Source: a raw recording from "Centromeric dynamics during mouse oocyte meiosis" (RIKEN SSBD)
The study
A set of confocal time-lapses of mouse oocytes in meiosis, concerning SUMO, PIAS ligases, Sgo2 and PP2A at centromeres, and centromeric cohesion.

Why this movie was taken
It is one of several recordings filed under Fig. 4A-C. Oocytes express dominant-negative PIAS tethered to kinetochores through CENP-C and a Rec8 fragment that is, by its name, either cleavable (Rec8f) or non-cleavable (Rec8f(nc)). This oocyte has the cleavable version; the collection allows the two to be compared. It was not chosen for what it shows and may be uneventful. Left panel: green is mNeonGreen on the fusion, magenta is H2B-mCherry (chromosomes), as a maximum projection of 10 planes 2.6 µm apart. Right panel: transmitted light, middle plane only. The field is 30 µm (0.119 µm per pixel). There are 161 frames about 5.86 min apart, from 0 to 937.1 min. The stage at the first frame is not recorded. Whole-field jumps are probably microscope re-centring. Images are smoothed, gamma 0.8, with one fixed contrast per channel, so a weak channel may show mostly background; bleaching is uncorrected. The projection hides depth.

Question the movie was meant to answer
Where is the tethered fusion seen over time, and how do the chromosomes behave in an oocyte expressing it?

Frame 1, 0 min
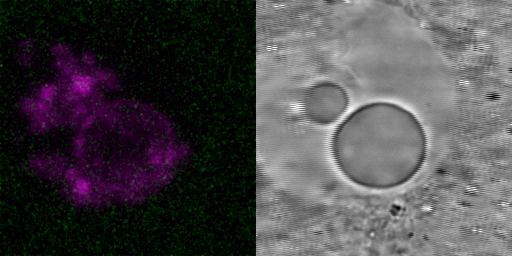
This mouse oocyte is arrested in prophase of meiosis I, with its nucleus, the germinal vesicle, still intact. The smooth nucleoplasm stands apart from granular cytoplasm and holds one large nucleolus, about 11 µm across, and a smaller one beside it. H2B-mCherry shows uncondensed chromatin forming a shell around the large nucleolus and clumps around the smaller one. The brightest clumps are probably chromocentres, where pericentromeric heterochromatin gathers. A nucleolus-surrounding arrangement like this usually marks a nearly or fully grown oocyte competent to resume meiosis, though the projection cannot show whether the shell is complete.

When arrest ends, CDK1 activity normally rises, the envelope breaks down, and homologues held by chiasmata condense as bivalents and align on a spindle. At anaphase I, separase cleaves Rec8 on the arms, while Sgo2-PP2A keeps centromeric Rec8 dephosphorylated and uncut, so sister chromatids stay joined until meiosis II.

The fusion's CENP-C part should carry dominant-negative PIAS to kinetochores, testing whether local SUMO ligase activity matters there. Its Rec8 fragment should let separase cut it, possibly releasing the mNeonGreen part or the PIAS part, depending on the order of the pieces. The fusion forms no foci on the chromatin yet. The faint mNeonGreen-channel signal is about twice as strong over the cytoplasm as over the nucleus, so the fusion may already be present but kept out of the nucleus; cytoplasmic autofluorescence could look the same.

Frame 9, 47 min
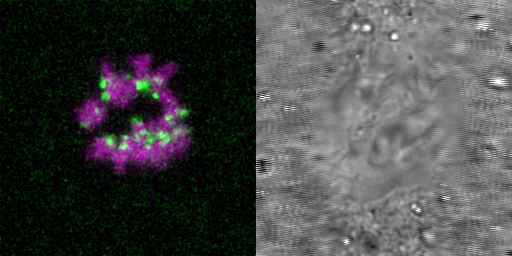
The oocyte has resumed meiosis. The smaller nucleolus is gone from the imaged plane by 18 min while the nuclear outline persists. By 23 min that sharp outline and the large nucleolus are gone too, and the chromatin has drawn together, so the envelope probably broke down between 18 and 23 min. Rising CDK1 activity probably drives both nucleolar disassembly and condensation of the chromatin into the compact masses, with projecting arms, seen now.

The fusion emerges as faint foci at about 23–29 min and sharp, bright ones by 41 min, a pattern that fits kinetochores. This abrupt onset after breakdown suggests that cytoplasmic fusion gained access to the centromeres, making dispersal a better explanation than scarcity for its earlier absence; cell-cycle-controlled CENP-C binding could also contribute.

The chromosomes now ring a central space, with many foci on the inner side and arms outward. In other mouse oocytes, early prometaphase chromosomes surround a forming microtubule mass this way, but microtubules are unlabelled here.

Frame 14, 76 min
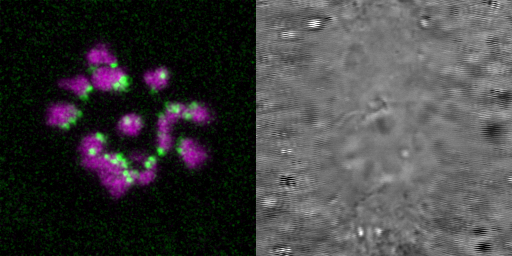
The chromosomes are individualizing and spreading outward in prometaphase I. The crowded masses at 47–53 min give way by 64 min to rounder, better-separated bodies, and the ring widens from about 14 to 19 µm. Some bodies are probably single bivalents, but there are too few to account for the 20 expected, so others still overlap. Condensation would resolve the chromosomes, while a growing microtubule mass probably pushes them apart. In other mouse oocytes they gather into such a prometaphase belt, with kinetochores toward the spindle and arms outside. Most foci face inward here, which fits, but a body inside the ring may simply lie at another depth.

The fusion stays in sharp foci, sometimes paired on one body, as expected for the two homologous centromeres of a bivalent. One thin chromatin strand now has foci near both ends; it may be a bivalent under tension, or overlapping neighbours. The foci show no clear loss, consistent with separase still being inactive.

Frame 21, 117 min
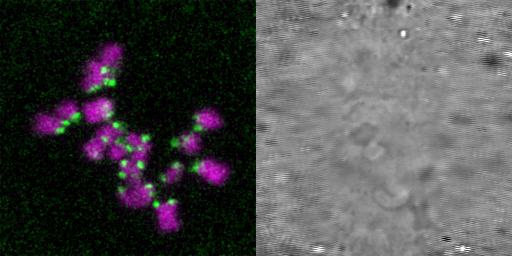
The oocyte is still in prometaphase I, and the chromosomes' ring has opened as individual bivalents resolve. From 82 to 94 min the crowded arcs break into separate bodies. By 105 min many chromosomes lie across the former central space, and by 117 min they form an irregular band with a few outliers, while the whole set has spread from about 19 to 22 µm. The microtubule mass is probably reorganizing and carrying chromosomes with it, but a belt tilting in depth could look similar in projection. No compact plate has formed.

The thin strand noted at 76 min was a chain: it separates into several bodies, including a rod with fusion foci at both ends, about 4 µm apart at 94 min, and a shorter neighbour with the same arrangement. This fits bivalents whose homologous centromeres are being pulled apart while chiasmata hold, though stable bipolar attachment cannot be inferred. The fusion remains in sharp kinetochore-like foci, with no sign of release or homologue separation.

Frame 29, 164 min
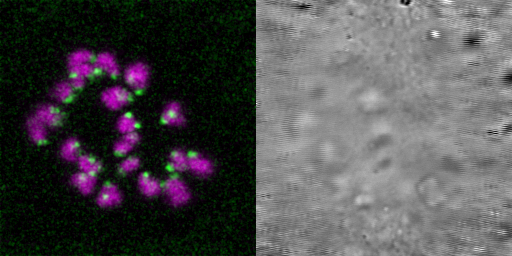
The oocyte remains in prometaphase I, its bivalents rearranging without aligning. Individual bodies leave the irregular band between 123 and 141 min, and by 158 min most chromosomes surround an open space about 6–8 µm across, with a short chain along one side and a few bodies beyond. The set still spans about 22 µm, so it has been redistributed rather than enlarged. Changing neighbours suggest chromosomes are moving over a microtubule mass, though the mass rotating in depth could contribute. The reopening argues against the 117 min band having been the start of a plate.

Roughly 18–20 bodies can now be told apart, close to the 20 expected bivalents and far from 40 separated homologues, so arm cohesion is probably holding. Most outer bodies point their fusion foci inward, consistent with kinetochores facing spindle microtubules, and several carry two. The foci stay sharp, giving no sign of separase cleavage.

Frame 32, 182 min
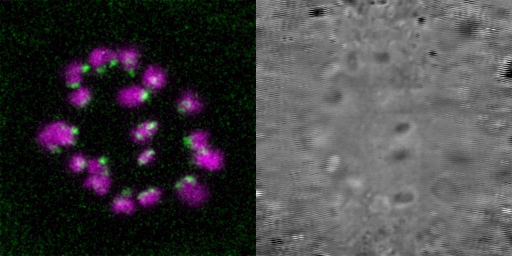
The bivalents are spreading around the rim of the prometaphase array, leaving only two or three inside. Between 164 and 182 min the lopsided set rounds into a ring still about 22 µm across, as bodies on the side with outliers shift apart and the space around the inner bodies opens. In other mouse oocytes, an early prometaphase belt encircling the spindle looks like this down the spindle axis. Here microtubules probably carry chromosomes to the surface of their mass, although turning of the array could contribute.

The short inner chain shrinks as its upper two bodies become one compact mass by 176 min; overlap in depth or tilting is likelier than a real merger. About 19 bodies remain distinguishable, arguing against homologue separation.

The fusion still marks kinetochore-like foci. Many face inward, but more now overlie chromatin and look paler, probably because of changed orientation or focus; this is no clear evidence of release.

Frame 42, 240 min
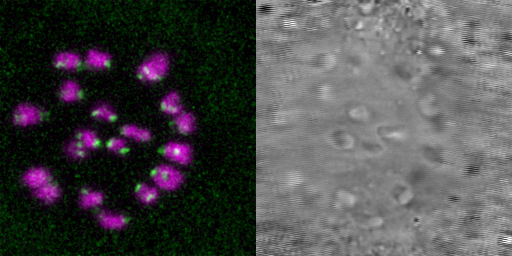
The oocyte stays in prometaphase I, but some bivalents are moving inside the rim. Two from one side enter the open interior by about 199 min, and by 223 min five bodies form an inner cluster within a ring of about 14. The whole set remains about 22 µm across and no compact plate forms. If this view is down the spindle axis, as suspected at 182 min, these bivalents may be moving from the belt into the spindle. Several inner and rim bodies also appear in the single transmitted-light plane at 240 min, suggesting similar depths. The ring becomes uneven between 228 and 240 min, perhaps as microtubule attachments change.

The compact inner mass separates again by 211 min, confirming that it was overlap. Several inner bivalents show fusion foci near opposite ends, only about 2 µm apart in projection, so either tension is modest or their axes tilt in depth. Most rim foci still face inward. About 19 bodies and persistent foci give no sign of homologue separation or fusion release.

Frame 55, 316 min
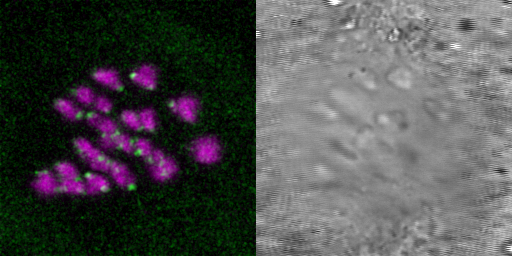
The oocyte remains in prometaphase I, but its bivalents are starting to share an axis as the ring closes. The inner bivalents already lie roughly parallel at 252–264 min. By 281 min bodies crowd together on one side, and by 316 min many bivalents, including several central ones, lie in diagonal rows. The set shrinks from about 21 to 16 µm in one direction while staying about 22 µm in the other. A bipolar spindle is probably organizing from the microtubule mass, although tilting of the whole array could produce much of this flattening.

Several elongated or two-lobed bivalents carry fusion foci near opposite ends, as expected if their homologous kinetochores face opposite poles along that diagonal. Axes lying in the image plane weaken my earlier suggestion that this view was down the spindle axis. A few outer bodies remain apart, so alignment is incomplete.

No two chromosome sets are separating. The fusion still forms foci; some look paler, but overlap, focus or bleaching could explain that without cleavage.

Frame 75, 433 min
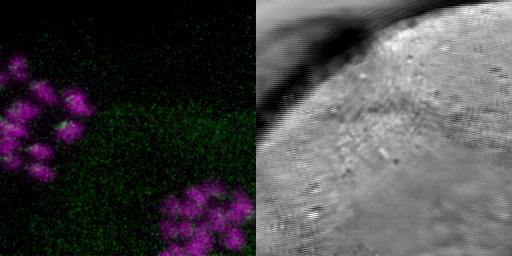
The oocyte separates its homologues in anaphase I between 422 and 428 min. From 334 to 416 min its bivalents drew into a tighter mass, with many fusion foci at opposite ends along the shared diagonal. The outlying bivalents joined this mass only by 422 min, so the set was compact but not a thin, tidy plate. At 428 min two chromosome sets lie about 17 µm apart, centre to centre, and by 433 min at least 23 µm, along roughly that same axis, supporting the earlier bipolar-spindle reading. None trails between them, and one set is near the oocyte's edge, probably the future polar-body side. Overlap at 428 min and clipping at 433 min prevent a count or a test of whether sisters remain paired.

Abrupt separation implies that APC/C activation released separase to cleave arm cohesin. The fusion's foci stay sharp on the outer set at 428 min but are faint on the inner one, and are weak on both by 433 min. Cleavage of the Rec8 fragment could contribute, but the brightest foci had already lost about half their contrast between 111 and 422 min, H2B dims at the same moment, and depth changed with the jump in field. Diffuse mNeonGreen in the cytoplasm also roughly doubled between about 170 and 416 min, so most of that haze was not released by this burst of separase.

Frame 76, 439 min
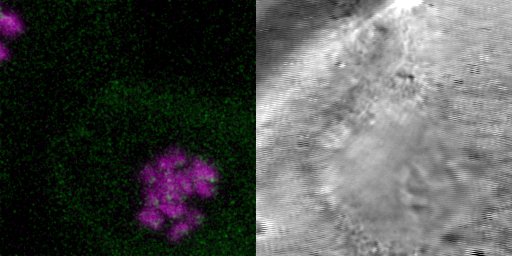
The oocyte is still driving the two chromosome sets apart, now in late anaphase I. The gap between their visible edges widens from about 13 to at least 20 µm, although depth is hidden. An elongating spindle probably carries them. The set near the oocyte's edge is almost out of view; its remaining bodies overlie the area beyond the cell boundary seen in transmitted light. This fits entry into a forming polar body, but no furrow or polar body is visible and a depth difference could mislead.

The inner set, now fully in view, has packed into a clump about 9 by 11 µm, as expected for chromosomes drawn to one pole. It is too crowded for counting or testing sister pairing.

Weak fusion foci remain scattered over this clump and are somewhat clearer than at 433 min, so kinetochores still carry fusion well after separase acted. The earlier faintness of this set was therefore at least partly its position and depth, and complete cleavage of the kinetochore pool is unlikely.

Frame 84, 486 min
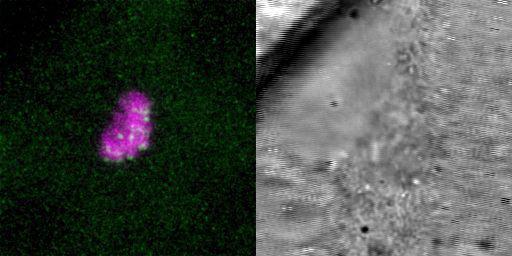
The oocyte is probably passing from late anaphase into the end of meiosis I, with its retained chromosomes packed at the inner spindle pole. The loose clump of 439 min tightens into a crescent by 457 min, about 9 µm long and 3–4 µm thick, and becomes a stubbier bean by 480–486 min. Compaction probably explains much of the H2B brightening, and no nucleus has re-formed.

Fusion foci line mostly the convex, inner face by 469–486 min, as expected if kinetochores lead poleward and arms trail toward the sister set. That set is out of view. A smooth, granule-poor zone between the crescent and oocyte edge probably holds remaining spindle, but no furrow or polar body is visible.

The foci look a little brighter from about 463 min, but their contrast rises only by about a quarter while packed H2B brightens by about half. Crowding and focus are enough to explain this, so there is no good evidence that new fusion is loading. Foci that survived anaphase argue that kinetochores kept a share of the fusion throughout.

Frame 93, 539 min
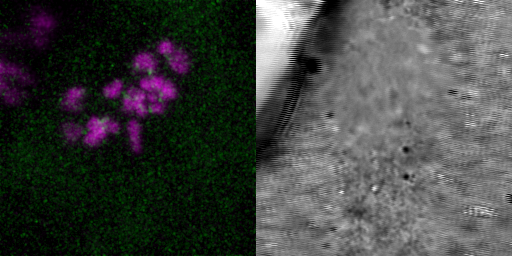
The oocyte has probably gone straight from meiosis I into prometaphase II. The retained chromosomes stay tightly packed until about 504 min, stretch into a chain about 10 µm long by 515 min, and break into separate bodies between 521 and 527 min. By 539 min they are scattered over about 15 by 13 µm, more than the clump covered face-on at 439 min, so tilting alone cannot explain the spread. They remain condensed and no nucleus re-forms, consistent with CDK1 activity recovering and a new spindle pushing them apart.

The sister set reappears as dim, diffuse masses beyond the oocyte's edge. This strengthens the polar-body reading, though no membrane or furrow is visible.

Only about 10–12 bodies can be told apart, so many overlap. Scatter could reflect ordinary spindle assembly or early loss of sister cohesion; this view cannot decide. Fusion foci persist at 527 min, then look sparser and weaker at 539 min, perhaps through changed depth or bleaching.

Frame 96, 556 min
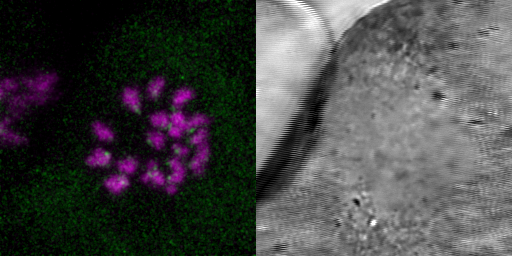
The oocyte is in prometaphase II, its chromosomes spreading outward around a new, probably growing, microtubule mass. The branched scatter of 545 min becomes two arms around a gap by 551 min, then a lopsided ring at 556 min. The set is still only about 15 by 14 µm, so bodies have mostly been redistributed, much like the prometaphase I belt, although turning in depth could help open the gap. A smooth, granule-poor cytoplasmic zone surrounds the chromosomes, consistent with organelles being excluded from a forming spindle.

About 18 bodies are now distinguishable, close to the 20 sister pairs expected and far from 40 single chromatids. Centromeric cohesion has therefore probably survived anaphase I, weakening the 539 min worry about early loss, though overlap limits the count.

Fusion foci are again clear from 545 min, several facing inward, so their weakness at 539 min was probably due to depth, not bleaching. A rounded outline now meets the oocyte surface at a notch beside the dim sister set, which probably lies in an extruded polar body.

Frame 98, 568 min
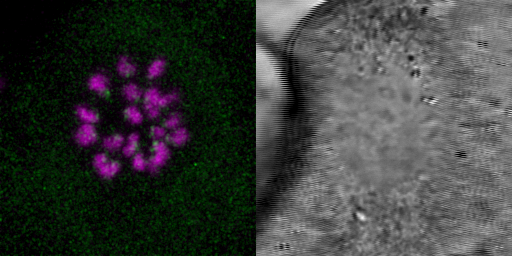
The oocyte stays in prometaphase II, with its chromosomes still arranged around a probable microtubule mass. The crowded arc of 556 min resolves by 562 min into mostly separate bodies, making a ring with several bodies inside. By 568 min a few overlap again, but most keep their neighbours and the set is still about 13–14 µm across, so this is local shuffling rather than new spreading or alignment. About 18–19 bodies remain distinguishable, supporting the view that most sister pairs are intact. The granule-poor cytoplasm still surrounds them, consistent with a forming spindle.

Fusion foci persist, many on inward faces, as expected if kinetochores face spindle microtubules. There is no clear sign of renewed separase cleavage.

The sister set drifts away from the retained chromosomes, the visible gap growing from about 3–4 to 8 µm, while the rounded outline presses a shallow hollow into the oocyte surface. The polar body is probably shifting against the oocyte, or both are rotating together; neither requires active chromosome transport.

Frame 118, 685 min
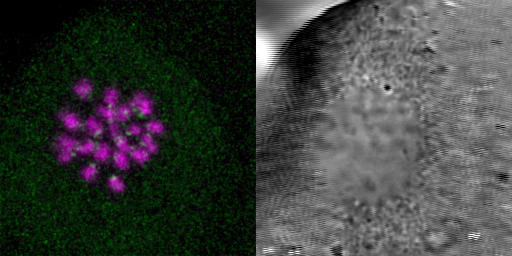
The oocyte holds its chromosomes condensed in meiosis II, probably on a maturing spindle, with no sign of anaphase. Between 568 and 609 min they redistribute from a ring with gaps into a filled disc of about 20 bodies, many outer ones radial with the fusion focus inward. Mouse centromeres lie near one chromosome end, so arms pointing outward fit a rosette around the spindle axis. Shadows scattered across the granule-poor zone at 586–627 min, if chromosomes, suggest many share one depth, favouring a metaphase II plate seen face-on over a hollow prometaphase array, though depth is hidden.

The disc draws in to about 12 µm by 668 min and loosens to 13–14 µm by 685 min, more likely shuffling or tilting than progress.

The count still matches 20 sister pairs, supporting preserved centromeric cohesion, and the persistent though faint fusion foci give no clear sign of renewed separase cleavage. The sister set leaves view after about 627 min, probably as the polar body shifts.

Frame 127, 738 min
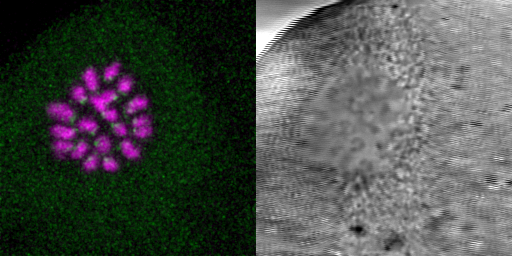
The oocyte keeps its chromosomes condensed in meiosis II, and they settle into a more regular rosette without starting anaphase. The outlying bodies of 685–691 min are taken into a rounder rim by 720–726 min. By 738 min about 13 bodies, many elongated and radial, surround five or six inner ones. The set still spans about 13 µm, so spindle forces are probably reshuffling chromosomes rather than moving them apart.

An apparent long rod among the inner bodies at 703 min resolves into separate bodies by 715 min, so it was overlap. A central gap widens at 720–726 min and then mostly fills, showing that positions stay mobile. This fits a face-on metaphase II plate, but a prometaphase belt tilting in depth remains possible.

About 19–20 bodies still argue that sister pairs are intact. The fusion remains in faint foci, often on inward ends, with no sign of separase release. Metaphase II arrest is the expected state, but is not yet established here.

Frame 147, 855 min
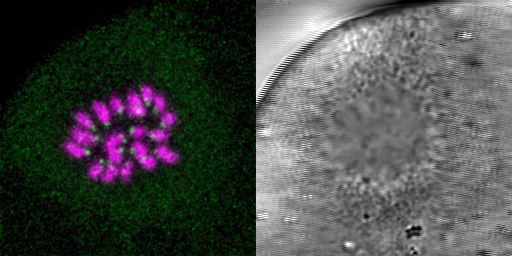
The oocyte still holds its chromosomes condensed in meiosis II. The rosette stays largely stable until about 814 min, then changes shape. Through 779–814 min, rod-like shadows in the single transmitted-light plane are arranged much like the H2B bodies, so many chromosomes probably share that depth, strengthening the face-on metaphase II plate reading.

From about 820 min the set narrows, and by 838 min it is roughly 11 µm across one diagonal and 14 µm along the other, with bodies crowding together. By 855 min it is still oval, with a curved outer row separated by a gap from an inner cluster. The shadows still match many H2B bodies at 838–849 min and weaken only at 855 min. Chromosomes shifting within the plate are therefore a better explanation for the narrowing than a large tilt, though a slight tilt or focus shift probably adds to it by 855 min.

About 20 bodies are distinguishable at 779–797 min and nearly as many at 855 min, so sister pairs are probably intact. The fusion's foci remain, mostly on inward ends, without lasting loss. More than 400 min after anaphase I, this fits metaphase II arrest, which in other mouse oocytes depends on Emi2 restraining APC/C and thus separase [PMC1794241].

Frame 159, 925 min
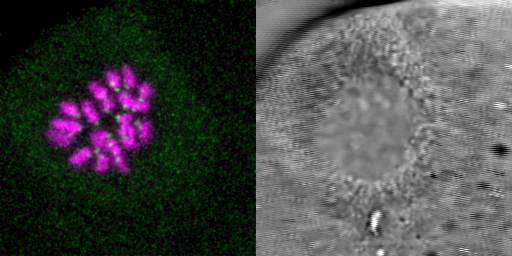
The oocyte keeps its chromosomes condensed in meiosis II, still rearranging them within the plate without starting anaphase. The set stays about 12–14 µm across while its outline changes. A rim body standing apart at 867–879 min is back among its neighbours by 890 min, and the central gaps shift and partly close by 925 min. Such small moves fit chromosomes adjusting on a dynamic spindle, though the whole array may also be rocking.

Rod-like shadows match the H2B bodies again in the transmitted-light plane by 861 min and are clear, many of them radial, at 884–890 min. The weak match at 855 min was therefore brief, and a face-on plate remains the best reading. By 925 min pale patches replace many dark shadows, probably because the chromosomes have moved slightly out of focus.

About 19–20 bodies remain distinguishable, and fusion foci persist mainly on inward ends. Almost 500 min after anaphase I, the oocyte therefore shows no sign of sister separation or separase-driven release, which strengthens the case for metaphase II arrest with centromeric cohesion intact.

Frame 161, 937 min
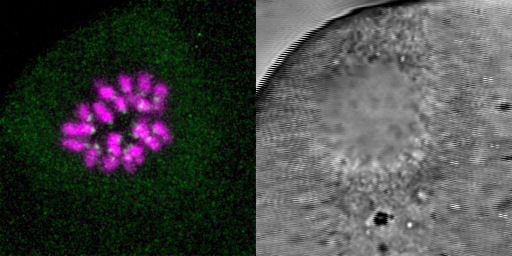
The oocyte ends the recording with its chromosomes still condensed in meiosis II and no anaphase, about 500 min after homologue separation. It makes only local adjustments: two rim bodies that overlapped at 925 min lie as separate, parallel rods by 937 min, and the central gap reopens. The set stays about 14 µm across its longer axis, so the plate is probably flexing or tilting slightly on its spindle. Radial streaks return faintly in the transmitted-light plane at 931 min and blur again by 937 min, supporting slight focus shifts behind the pale patches.

About 19–20 bodies remain, and the fusion still marks foci mostly at their inward ends, as expected for intact sister pairs in metaphase II arrest. Kinetochore-tethered fusion therefore did not visibly prevent homologue separation or cause wholesale loss of sister cohesion in this oocyte. Whether cleavage released its PIAS activity cannot be judged from this oocyte alone.

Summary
The oocyte began arrested in prophase I, with chromatin around its nucleoli. Its nuclear envelope broke down at about 18–23 min, and the chromatin condensed into bivalents, their homologues presumably held by chiasmata. Through prometaphase I they spread into a ring and repeatedly rearranged, probably on a growing microtubule mass (unlabelled here), much like the prometaphase belt of other mouse oocytes [PMC12457643]. From about 316 min they began to share an axis, and between 422 and 428 min two chromosome sets separated along it. This implies that APC/C released separase to cut arm cohesin. The outer set probably entered a polar body. The retained set packed together and dispersed again by 527–539 min without re-forming a nucleus, as expected if CDK1 activity recovered. Its chromosomes then formed a rosette, probably a metaphase II plate seen face-on. About 19–20 bodies remained to 937 min, suggesting intact sister pairs. In other mouse oocytes, Sgo2 protects that centromeric cohesion [PMC5612927] and Emi2 maintains the arrest [PMC1794241].

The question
The movie answers it partly. The fusion is undetectable in the intact nucleus (0 min) and forms kinetochore-like foci by 41 min. The brightest foci peak at about 90–110 min and lose roughly half their contrast before anaphase. They weaken further through anaphase I (428–439 min) but never vanish, and persist in meiosis II (685, 937 min) on about 20 bodies. When all foci before anaphase are compared with all foci of the retained set, that further loss is only about a quarter. In three oocytes with the non-cleavable version the loss overlaps that in three with the cleavable one, so fading here is not evidence of cleavage; dimming, depth and focus could explain it. The chromosomes condense, separate as homologues at 422–428 min and stay condensed, probably as sister pairs, to the end. Projection, overlap and clipping limit counts and kinetochore assignment, and a few oocytes cannot show whether releasing tethered PIAS inhibition changed anything.

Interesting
1. The fusion marks centromeres only after envelope breakdown. The faint signal at 0 min is about twice as strong over the cytoplasm as over the nucleus, so exclusion is likely, though autofluorescence could mimic it and CENP-C may bind only in M phase. Adding a nuclear localization signal, or blocking CDK1 after breakdown, could separate these.

2. A diffuse mNeonGreen haze fills the cytoplasm in meiosis II (685, 937 min), but most of it is already there before anaphase: it roughly doubles between about 170 and 416 min. It also rises in non-cleavable oocytes. Separase release is therefore not its main source; newly made fusion exceeding its binding sites is likelier, with depth and autofluorescence possible. Blocking translation, and photobleaching foci, would help.

3. Anaphase I began about 6.7–6.8 h after envelope breakdown, from a compact but untidy set. Other oocytes here, cleavable or not, began about 6–7 h after their foci appeared, so nothing marks this timing as abnormal. Elsewhere, the mouse meiosis I checkpoint responds only weakly to a few misaligned bivalents [PMC3898714].

4. In meiosis II, two of three non-cleavable oocytes had several chromosomes scattered off the plate, while this oocyte had none and two other cleavable ones settled with about one. Lingering PIAS inhibition might disturb alignment or cohesion, but I have low confidence with so few cells. Counting chromatids and kinetochores in many oocytes of both kinds would test it.

